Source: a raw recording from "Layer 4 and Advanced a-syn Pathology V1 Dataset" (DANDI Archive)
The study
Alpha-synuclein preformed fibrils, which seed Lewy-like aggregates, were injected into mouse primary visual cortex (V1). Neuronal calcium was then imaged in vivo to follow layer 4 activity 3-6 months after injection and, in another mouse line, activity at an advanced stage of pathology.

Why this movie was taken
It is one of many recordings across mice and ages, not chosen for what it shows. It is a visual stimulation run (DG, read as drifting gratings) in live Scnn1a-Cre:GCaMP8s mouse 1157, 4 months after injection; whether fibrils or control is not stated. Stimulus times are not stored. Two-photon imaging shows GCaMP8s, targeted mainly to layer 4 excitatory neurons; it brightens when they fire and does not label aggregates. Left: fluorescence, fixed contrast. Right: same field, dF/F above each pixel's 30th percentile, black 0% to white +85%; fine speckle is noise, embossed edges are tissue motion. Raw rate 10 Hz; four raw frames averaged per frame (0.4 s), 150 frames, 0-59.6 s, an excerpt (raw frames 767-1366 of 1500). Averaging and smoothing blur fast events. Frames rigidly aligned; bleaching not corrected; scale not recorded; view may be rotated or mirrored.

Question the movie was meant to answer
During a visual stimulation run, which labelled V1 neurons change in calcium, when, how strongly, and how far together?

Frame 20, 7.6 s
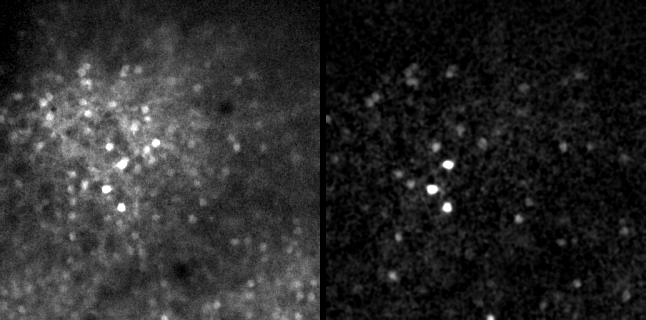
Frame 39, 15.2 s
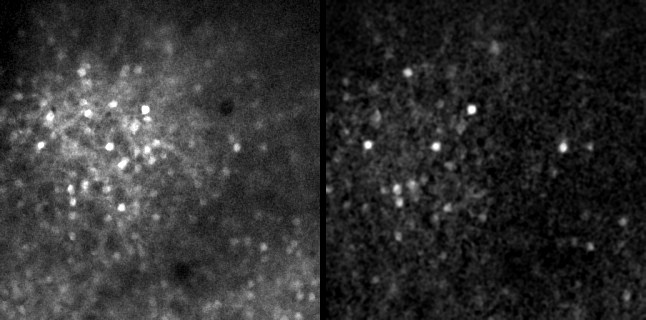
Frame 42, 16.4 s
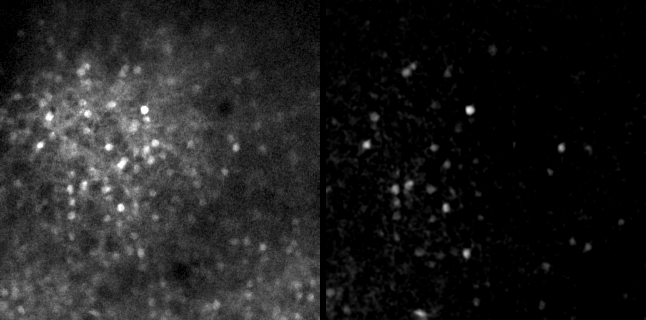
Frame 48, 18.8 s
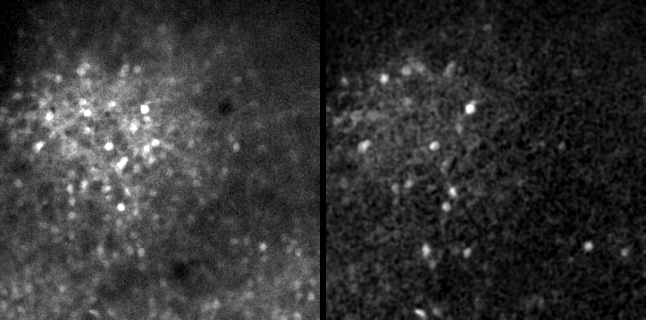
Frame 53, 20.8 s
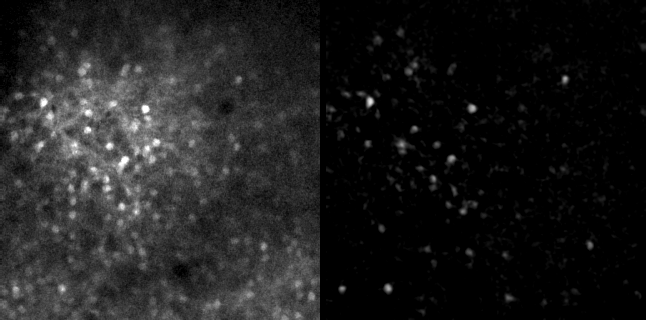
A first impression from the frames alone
Strongly responsive neurons later appear as isolated dark holes while the tissue around them brightens. Frames: soma-sized dark spots appear when the neuropil is raised, and they seem to lie on neurons that were strong earlier. The lowest of the 7-8 s trio is dark at 42.4-42.8 s, the left one at 50.4-50.8 s, and the upper right one at 52.4 and 54.4 s. The upper member of the adjacent pair is dark at 54.4-54.8 s. Some holes persist over two frames and look round, without the paired bright flank that motion would leave. The notes put dark spots down to motion. Inference: these cells may be suppressed below an already raised calcium level by non-preferred or cross-oriented drive while their neighbours and the neuropil are excited. The main rival is arithmetic: a very bright soma dilutes an additive haze rise, and a high 30th-percentile baseline turns ordinary silence into a deficit.

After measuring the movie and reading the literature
Dark holes are mostly a matter of baseline
Some bright neurons look like black holes when the tissue around them glows, but their own light stays within its ordinary resting range, so the holes need no inhibition, although a dip of about a tenth or less could still be hidden.

First, what could not be tested. There are no stimulus times, so whether a non-preferred or crossed grating silences these cells cannot be asked. My tests also lack power for small dips: of planted 10% drops the raw-floor test finds 15% in this movie. I therefore claim only that the holes need no suppression, not that none occurs.

The holes are real pixels of the dF/F panel. Four of four named neurons, near its ceiling earlier, read near zero later while their surround rose; C at frame 132 is only dim. Rigid motion does not account for them: hole count follows global brightness (rho 0.74), not shifts (rho -0.02). Focus was not measured, and B's centroid moved by about 0.6 px.

Layer 4 somata sit in a haze of labelled neurites, which adds light to each of them. At the holes raw soma light is 285-418 units, above each cell's minimum in low-haze frames (241-327), and 10-54 of 150 frames are darker. It generally rises as the haze comes on: B 260 to 297. In 184 of 184 somata the floor rises with haze. A null in which soma and haze are independent in time makes 157-208 hole cell-frames against 123 observed, and B, C and D do not exceed it (p 0.08-0.70). The holes recur in five of five other movies, four mice in all.

The mechanism is less settled than the result. Dilution alone makes no hole in a silent simulated cell; noise, or activity lifting the 30th percentile, must be added. Yet across cells the lift of the 30th percentile does not predict holes (rho 0.13, p=0.09). The panel's 30th-percentile reference, clipping at zero and four-frame averaging all shape the black spot; the one-minute excerpt sets the percentile. I infer that haze is out-of-plane neuropil.

Against my reading: net of haze, hole frames sit at the 1st-15th percentile of each cell, with B at frame 128 its lowest. Some other movies have more cells above the null than chance, up to 36 of 137 in rec_16238772, where drift breaks the null; in others it is unexplained. Against the nearest earlier low-haze frame, 31% of holes here are darker.

The dandiset record has no analysis, and I found no paper. The nearest known work is FISSA, on neuropil contamination and false negative signals; grating-driven neuropil and real negative deviations are also known. Nothing biological is left as new, and nothing here bears on synuclein.

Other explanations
1. Real suppression during population drive (about 12%). Seen against: at onset B goes 260 to 297, A 256 to 315 then 286/309, D 357 to 382/374/400, and the null needs no suppression. Not excluded: net soma (slope 1) in hole frames sits at the 1st-15th percentile of each cell; the raw-floor test finds only 15% of planted 10% drops and 1% of 5% drops in main, against 62% of 15% and 94% of 20% drops. 2. Tissue motion or focus (about 2%): no relation to rigid shifts in main, weak in rec_16238966 and rec_16238772 (rho 0.27, 0.29); focus is not measured, and centroid shifts of about 0.6 px in B could dim it slightly. 3. Saturation: hole values (285-418) lie below the ceiling of ~510, so clipping cannot make them. 4. Slow drift: explains at least the most sub-floor cells of rec_16238772, where neuropil falls while somata rise, not main. 5. Active neighbours inflating the annulus: masked, B's net is at the 5th percentile at 127 but still the 1st at 128.

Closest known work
Nearest: PMC5823956 (FISSA; opened, passages): out-of-focus neuropil contaminates somata, subtraction can produce false negative signals, 5th-percentile baseline; same family, but their negatives come from subtraction, these from an unsubtracted dF/F with a higher percentile. PMC5519560 (opened, passages): grating-driven neuropil in V1 layer 2/3 is strong, cell dF/F generally weaker than neuropil, contamination scale about 0.6; same ingredient, no holes in the passages read. PMC7815594 (opened, passages): real negative deviations in calcium imaging from inhibited tonic cells; the reading not supported here. PMC6971207 (opened, passages): Scnn1a layer 4 somatic signal reduced while neuropil rises, over days. PMC8643497 (opened, passages): synuclein cortex imaging, neuropil-corrected, 8th-percentile baseline. Left as new: nothing biological.

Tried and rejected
Measurements against my reading. (a) Cells with more activity-raised baselines do not have more holes: holes vs (p30-p5)/p5 rho 0.13, p=0.09 in main, -0.11 to 0.18 elsewhere, ROI-level 0.09, p=0.2 in main; active fraction gives 0.28 in main, -0.06 to 0.22 elsewhere. My first draft's claim that each cell's own activity raises the baseline is therefore narrowed to the four named cells, where p30/p5 is 1.13-1.19. (b) 'Hole soma brighter than preceding quiet frame in 93%' used the darkest such frame; with the nearest it is 69% (median +7.7), with the median 73% (+7.5). (c) 2/9,200 below the low-haze floor is weak evidence, since haze lifts the soma; detecting all planted dips there was built in. (d) rec_16238772: 257/11,750; 31-36 of 137 cells pass p<0.05, about 7 expected; rec_16239080 7-14 of 72 (4 expected); rec_16238970 5-7 of 26 (1 expected); rec_16238966 5-10 of 62 (3 expected); rec_16238836 2-5 of 36 (2 expected). No cell passes false-discovery correction, but 121 shifts are too few for a fair test. Drift breaks this null in rec_16238772; in the others the excess is unexplained. At slope 1.15 rec_16238772's observed 746 exceeds the null mean 712, inside its interval 646-784. (e) Quantile-regression residuals at the holes were negative for all four cells, B at 128 the lowest of the clip (-30); frames chosen for being dark; A's slope of 3.03 is implausible. (f) Fixed subtraction of 0.7 or 1.0 gives 1st-23rd percentile. Also: holes go with brightness (rho 0.49) and, with brightness and annulus held, response size in main (partial 0.30), rec_16238966 (0.21), 0.01-0.10 in the other four; 58% of bright quiet cells have holes, 2.19 vs 4.83 per cell. A weak ~4 s global rhythm is untested against a log.

